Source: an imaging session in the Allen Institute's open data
# The spout moves first: a motor cortex neuron that finishes what noise starts

A mouse earned 115 rewards in a row with a water spout steered by one neuron in its motor cortex. On most trials the neuron burst just as the spout rushed in, and it looks as though the animal had learned to call the spout at will.

The order of events suggests something else. The neuron was nearly quiet for the first seconds of a typical trial, while flicker in its dim signal nudged the spout forward. It usually burst once the spout came within reach of the tongue, and the burst then pulled the spout the rest of the way. Half of its recorded neighbours brightened more modestly at the same time. Cortex and machine seem to have formed a positive feedback loop that noise set off. Near the end, as drinking waned, a different cell that had ignored some ninety rewards began to respond to them strongly.

## The circuit and the task

The recording comes from the primary motor cortex of a head-fixed, five-month-old female mouse, 125 micrometres deep, near the top of layer 2/3. The mouse carried the red calcium indicator jRGECO1a, which brightens when a cell fires. In such mice the indicator labels pyramidal neurons, and its signal halves within 0.1 to 0.2 seconds, as measured in visual cortex (PLoS One, 2018; PMC6181368). The mouse was also prepared for labelling noradrenaline neurons, but nothing identifies any signal here as theirs, and I treat the signals as cortical.

Nineteen hand-picked spots were followed at 19 frames per second. I call them cells, although the smallest may be dendrites or parts of cell bodies. Responses are given as percentage changes from resting brightness. They exclude a shared step of about 9% while the water valve was open, probably an artefact of the rig.

One cell, the conditioned neuron, controlled the spout. Each trial began with the spout withdrawn and a tone. Whenever the neuron's brightness exceeded a threshold, the spout stepped towards the mouth about a quarter of a second later, and brighter signals gave faster steps. Nine steps, about 6 millimetres, had to be made within ten seconds. The next lick then released water, and a new trial began about two seconds after the neuron had settled below threshold. The mouse completed runs of 7, 13 and 102 trials, and the experimenter made the task easier between runs. Numbers refer to the long final run unless stated otherwise.

Other work on this task shows that mice can raise a conditioned neuron's activity within tens of trials. Its response roughly doubles by trial 40, most surrounding cells change little, and local connections are altered ("Functional reorganization of motor cortex connectivity during learning", bioRxiv preprint, 2026; PMC12991118). In that study a pole on the spout let the whiskers feel its approach. This mouse's earlier training is unknown.

## 1. The neuron controlled the spout, but did not have to burst to earn water

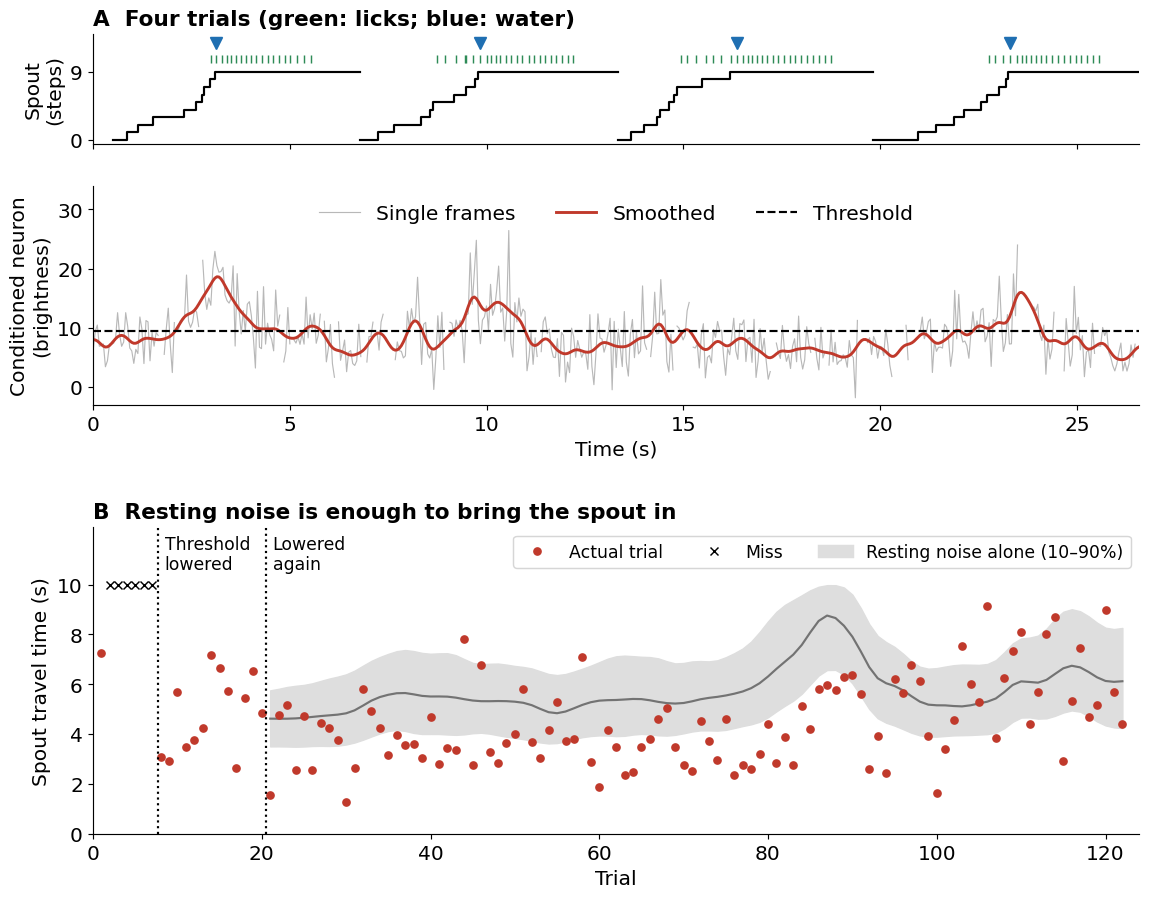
The link from cell to spout worked. The conditioned neuron's signal, passed through the machine's stepping rule, reproduces the outcome of all 122 trials. It also gives the spout's travel time with a typical error of 0.2 seconds (correlation 0.97).

The machine, however, could not tell firing from noise: after a pause, one bright frame could trigger a whole step. At rest the cell's brightness averaged 6.3 units and scattered by 3.2 from frame to frame. Successive resting frames were almost unrelated (correlation 0.04), as expected when few photons are being counted. The final threshold was 9.4, just one standard deviation above rest, and 16% of resting frames crossed it.

That was enough. In simulation, resting signal alone brought the spout home on 92% to nearly 100% of trials, depending on how the rest periods were sampled. It took a median of 5.1 to 5.8 seconds, against 4.2 seconds on real trials. On 13 of 102 real trials the neuron never produced a burst, meaning half a second at more than 65% above rest. It rose by only about 20% around reward, yet all 13 were rewarded. They took 6.0 seconds, compared with 4.0 seconds for trials with a burst. The third trial in the figure is one of them.

The neuron's firing therefore saved the mouse a second or two. It made almost no difference to whether water came.

## 2. Most bursts waited for the spout to come near

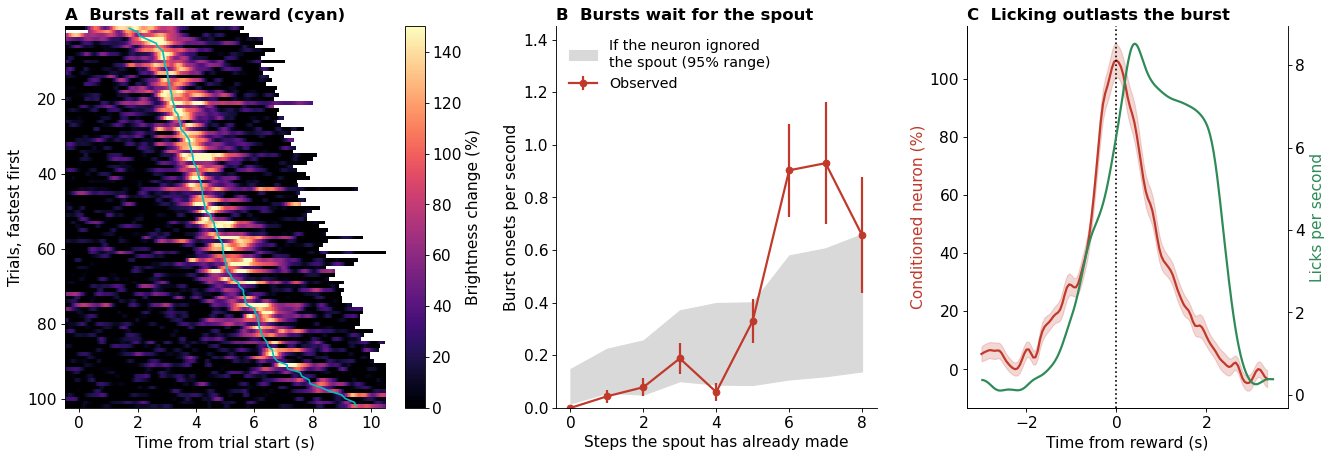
The bursts themselves were large and well timed. On average the neuron doubled its brightness, peaked at the moment of reward, and stayed above half of that peak from 0.6 seconds before to 0.9 seconds after. Given the speed of the indicator, this implies firing sustained for a second or more. The tone evoked no reliable response.

A cell that drives the spout will inevitably be active before reward, so the telling question is what came before each burst. While the spout had made four steps or fewer, bursts began at 0.08 per second. Once it had made five or more, they began at 0.62 per second, eight times as often. By the time a typical burst began, six of the nine steps were already done.

Waiting time does not explain this. Between two and four seconds into a trial, bursts began at about 0.1 per second if the spout was still far and 0.7 per second if it was near.

A subtler rival is that a slowly building burst pushes the spout forward before the burst is recognised. This accounts for part of the effect. A simulated spout started at arbitrary quiet moments in the same recording gave a near-to-far ratio of 1.8 (95% range 1.1 to 2.7). Started at the true trial times, it gave 5.5. Allowing for both elapsed time and the neuron's recent brightness, a near spout still made a burst four to five times as likely.

The probable mechanism is feedback through the mouse. The approaching spout is sensed, perhaps by the whiskers, the animal prepares to drink, the neuron is recruited, and the spout speeds up. Nobody moved the spout independently of the cell, so the loop is an inference from timing.

The neuron could also lead. Of the 87 bursts that began during the approach, 21 started with the spout still far away. In the two short runs, when higher thresholds gave noise less pull, so did three quarters of some 20 bursts. Bursts in the second run came about three seconds into the trial, just as in the long run, but with the spout only three or four steps in. The mouse's own timing may therefore contribute too.

## 3. The burst came as drinking began

The position at which bursts became likely was also the position at which the tongue first reached the spout. First contact came after five or six steps on 71 of 102 trials, a median of 0.8 seconds before reward. Bursts began a median of 0.2 seconds after that contact, although about a third began before it.

The neuron did not simply follow the tongue. Over the first 78 trials, when drinking was vigorous, it stood 95% above rest in the half second before reward, with the mouse making 3.8 licks per second. Between 1.5 and 2 seconds after reward, licking ran at 6.9 per second and the neuron had dropped to 20%. Nor did it stop when its job was done. Across all trials it was as bright in the second after reward (72%) as in the second before (62%), although the spout had already arrived.

A reachable spout was not always enough, either. On one failed trial in the first run, an early burst brought the spout in, but it stalled one step short for 5.6 seconds. The mouse licked it nine times and the neuron stayed at rest.

This profile would suit a cell involved in starting a bout of drinking, with the steady rhythm then left to brainstem circuits. That is a guess. Whisker contact, a postural adjustment or a surge of arousal could have the same timing, and none of them was measured here.

Brain movement is an unlikely source. The tissue did shift in depth by under a micrometre around reward. But similar shifts at other times left the neuron at rest (0%, from only 13 samples), whereas it brightened by 82% around rewards with little or no shift. Allowing for movement reduced its average response only from 70% to 59%.

## 4. Half of the neighbours joined the approach, and two followed the water

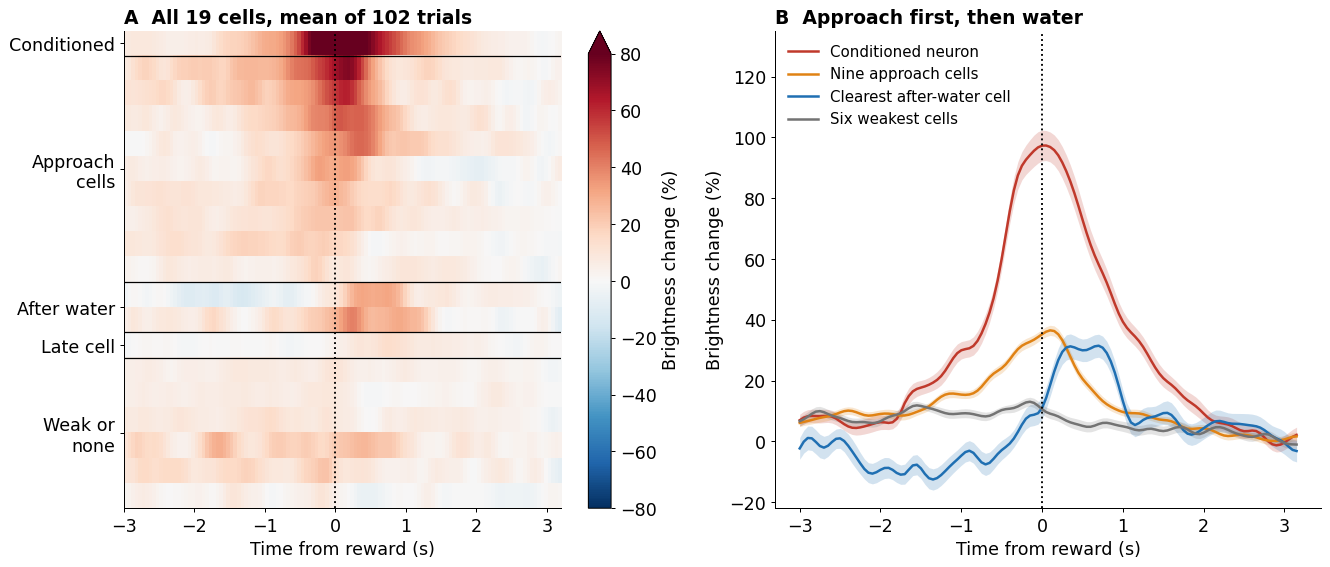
Nine of the 18 other cells brightened in the last 0.8 seconds before reward, by 8% to 35% over their level a couple of seconds earlier. Each exceeded what arbitrary timing would give. The pattern of strong and weak responders repeated between odd and even trials (correlation 0.89). As a group these approach cells peaked 0.1 seconds after reward and had lost about three quarters of their rise by one second, with the mouse still drinking.

None of them had any say over the spout, so their timing is not built in by the machine. Their activity suggests that the conditioned neuron, though the strongest responder, was one member of a wider group engaged by the approach. On trials without its burst, their rise above the pre-trial level fell from 28% to 15%. Yet they were not copies of it. One shared its trial-to-trial variation fairly closely (correlation 0.49), and the other eight did so weakly or not at all (about 0.3 or less). A common input acting on cells with largely independent fluctuations would produce this, as would the noise in such dim signals.

Two further cells responded mainly after water. The clearer one dimmed by 10% one to two seconds before reward, reached half of its response within about 0.1 seconds of reward, and stayed near 30% above rest for most of a second. It took over as the approach cells faded. Even this small sample thus distinguishes getting to the water from having it.

Stray light from surrounding tissue contributes to all these signals. Even the weakest cells rose by about 10% during trials, which is a reasonable estimate of that background. It could explain the smallest approach responses, but not the largest, nor a cell that dims while the others brighten.

## 5. Success rose because the threshold fell, and the spout slowed as the signal faded

The mouse succeeded on one of its first seven trials and on every completed trial thereafter. The jump coincided exactly with a drop in threshold from 16.6 to 10.3 units, accompanied by a higher gain. The neuron's activity from those first seven trials would have won all seven under the easier settings. Conversely, its activity in the final run would have won only about 2% of trials under the original ones.

There was little sign of learning within the long run. The response around reward averaged 86%, 99% and 93% in the first three sets of 20 trials. Travel time went from 3.9 to 3.7 to 3.5 seconds. Neither trend was reliable, and the neuron never developed a response early in the trial, where it would have saved the most time.

Performance then worsened. Median travel time rose from 3.7 seconds in the first third of the run to 5.7 seconds in the last, and the neuron's response fell from 92% to 72%. Its resting brightness had also faded by about 10%, much like that of its neighbours, probably through bleaching or drift in focus. Because the threshold was fixed, fewer noisy frames crossed it. Restoring the lost brightness in simulation removes half to three quarters of the slowdown.

A plausible reason for the lack of learning is that there was little to learn. Water came with or without a burst, so reward hardly distinguished one state of the circuit from another. This does not contradict learning in other sessions, and the approach response could itself have been learned on earlier days.

## 6. One cell woke up as drinking waned

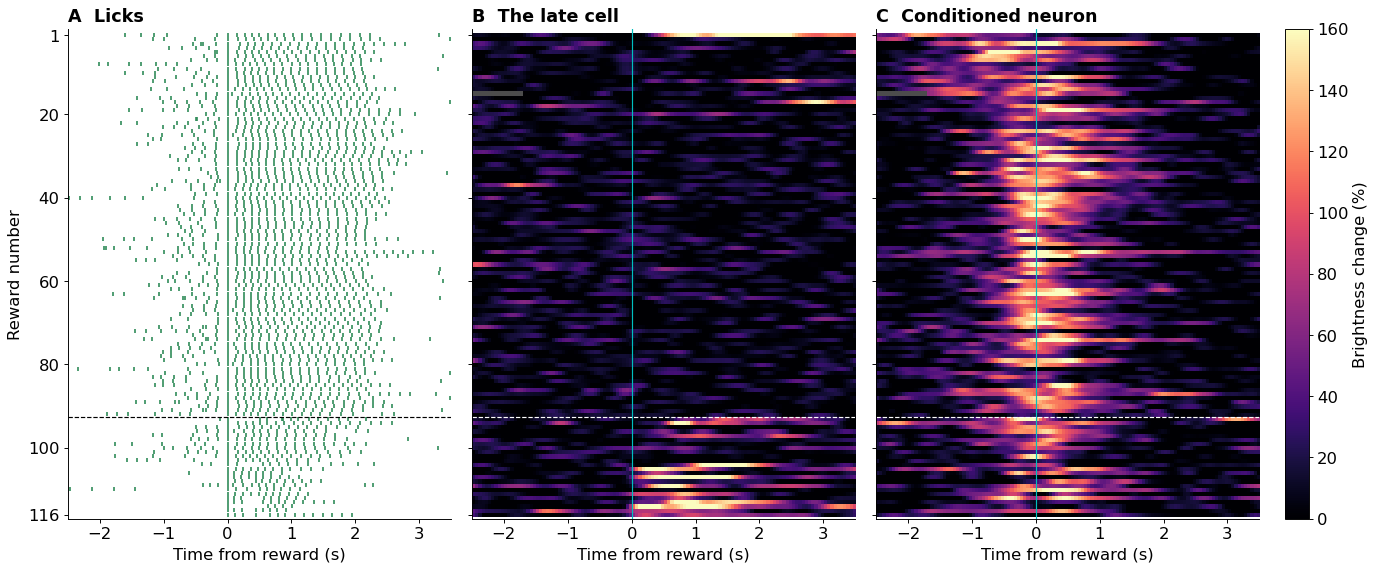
For the first 78 trials of the long run, drinking was stereotyped. The mouse licked ahead of the water on every trial and made about 18 licks per reward. In the last 24 trials, below the dashed line, this fell to 11 licks. The rhythm barely changed (7.6 versus 7.4 licks per second); the bouts just ended sooner. The mouse touched the spout ahead of its arrival on only three of the last 11 trials. After more than ninety rewards, satiety is the natural reading.

One cell changed sharply over the same period. Its response to water averaged −4% during the first 78 trials and 53% during the last 24. It exceeded 30% on 3 of the earlier trials and 13 of the later ones, at times rising by more than 150%. The change holds up after allowing for a search over all 19 cells and all dividing points (p < 0.001). The conditioned neuron, meanwhile, weakened but kept its timing.

The late cell had not merely drifted into view. Its resting brightness was steady, at 7.8 units before and 8.0 after, and it had produced occasional events throughout. The tissue did slide sideways by a micrometre or two late in the run, but the responses began before the largest shift. Most strikingly, the cell had responded by 129% to the very first reward of the session, before all but ignoring the next 91.

Among the late trials, it responded more when the mouse had not licked in anticipation: 90% on ten such trials, against 26% on the other fourteen. That comparison was made after seeing the data and needs repeating.

A second, otherwise nearly silent cell stirred over the same period. Six of its eight large events, which at least doubled its brightness and lasted up to five seconds, fell in the last 24 trials. Four of those six began right at reward. During both cells' events the brain moved sideways more than usual, by 0.8 to 0.9 micrometres between samples a second apart, against 0.5 otherwise.

One guess is that the late cell reports water arriving outside the practised routine, although the mouse did lick ahead of that first reward. The extra brain movement favours another: both cells may accompany a different action, such as wiping the mouth or shifting posture. Either way, a cell that seemed indifferent to reward for most of the session was among the strongest responders in another behavioural state.

## 7. Away from the spout, the cells were only loosely coupled

The start of a trial, with its tone and retreating spout, had little effect. Twelve of the 18 neighbours brightened by 6% to 16%, a rise so small and widespread that background activity or arousal could explain it.

No cell signals were available from the session's stimulus-free period. The nearest substitute is the 330 seconds when the mouse was not licking and the spout was far away or the trial had yet to begin. Pairs of cells were then only weakly correlated, at 0.06 on average, although noise pulls this figure down. Pairs with similar time courses around reward were slightly more correlated in these quiet periods too (rank correlation about 0.2). Discounting the signal common to all cells lowered that to about 0.13, no longer clearly above chance. Shared background light could thus explain it as well as connections within the approach group.

## What this session adds

These are 19 chosen cells in one mouse over 18 minutes. They show a conditioned neuron that, under an easy threshold, bursts mainly once the spout is near, neighbours that brighten then without controlling anything, and a reward response that appears as drinking wanes. The interpretation is that the interface tapped an existing approach-to-drink signal and fed it back on itself. That makes two testable predictions. Moving the spout in by motor alone should usually evoke the same burst, and holding it out of reach should make bursts much rarer.

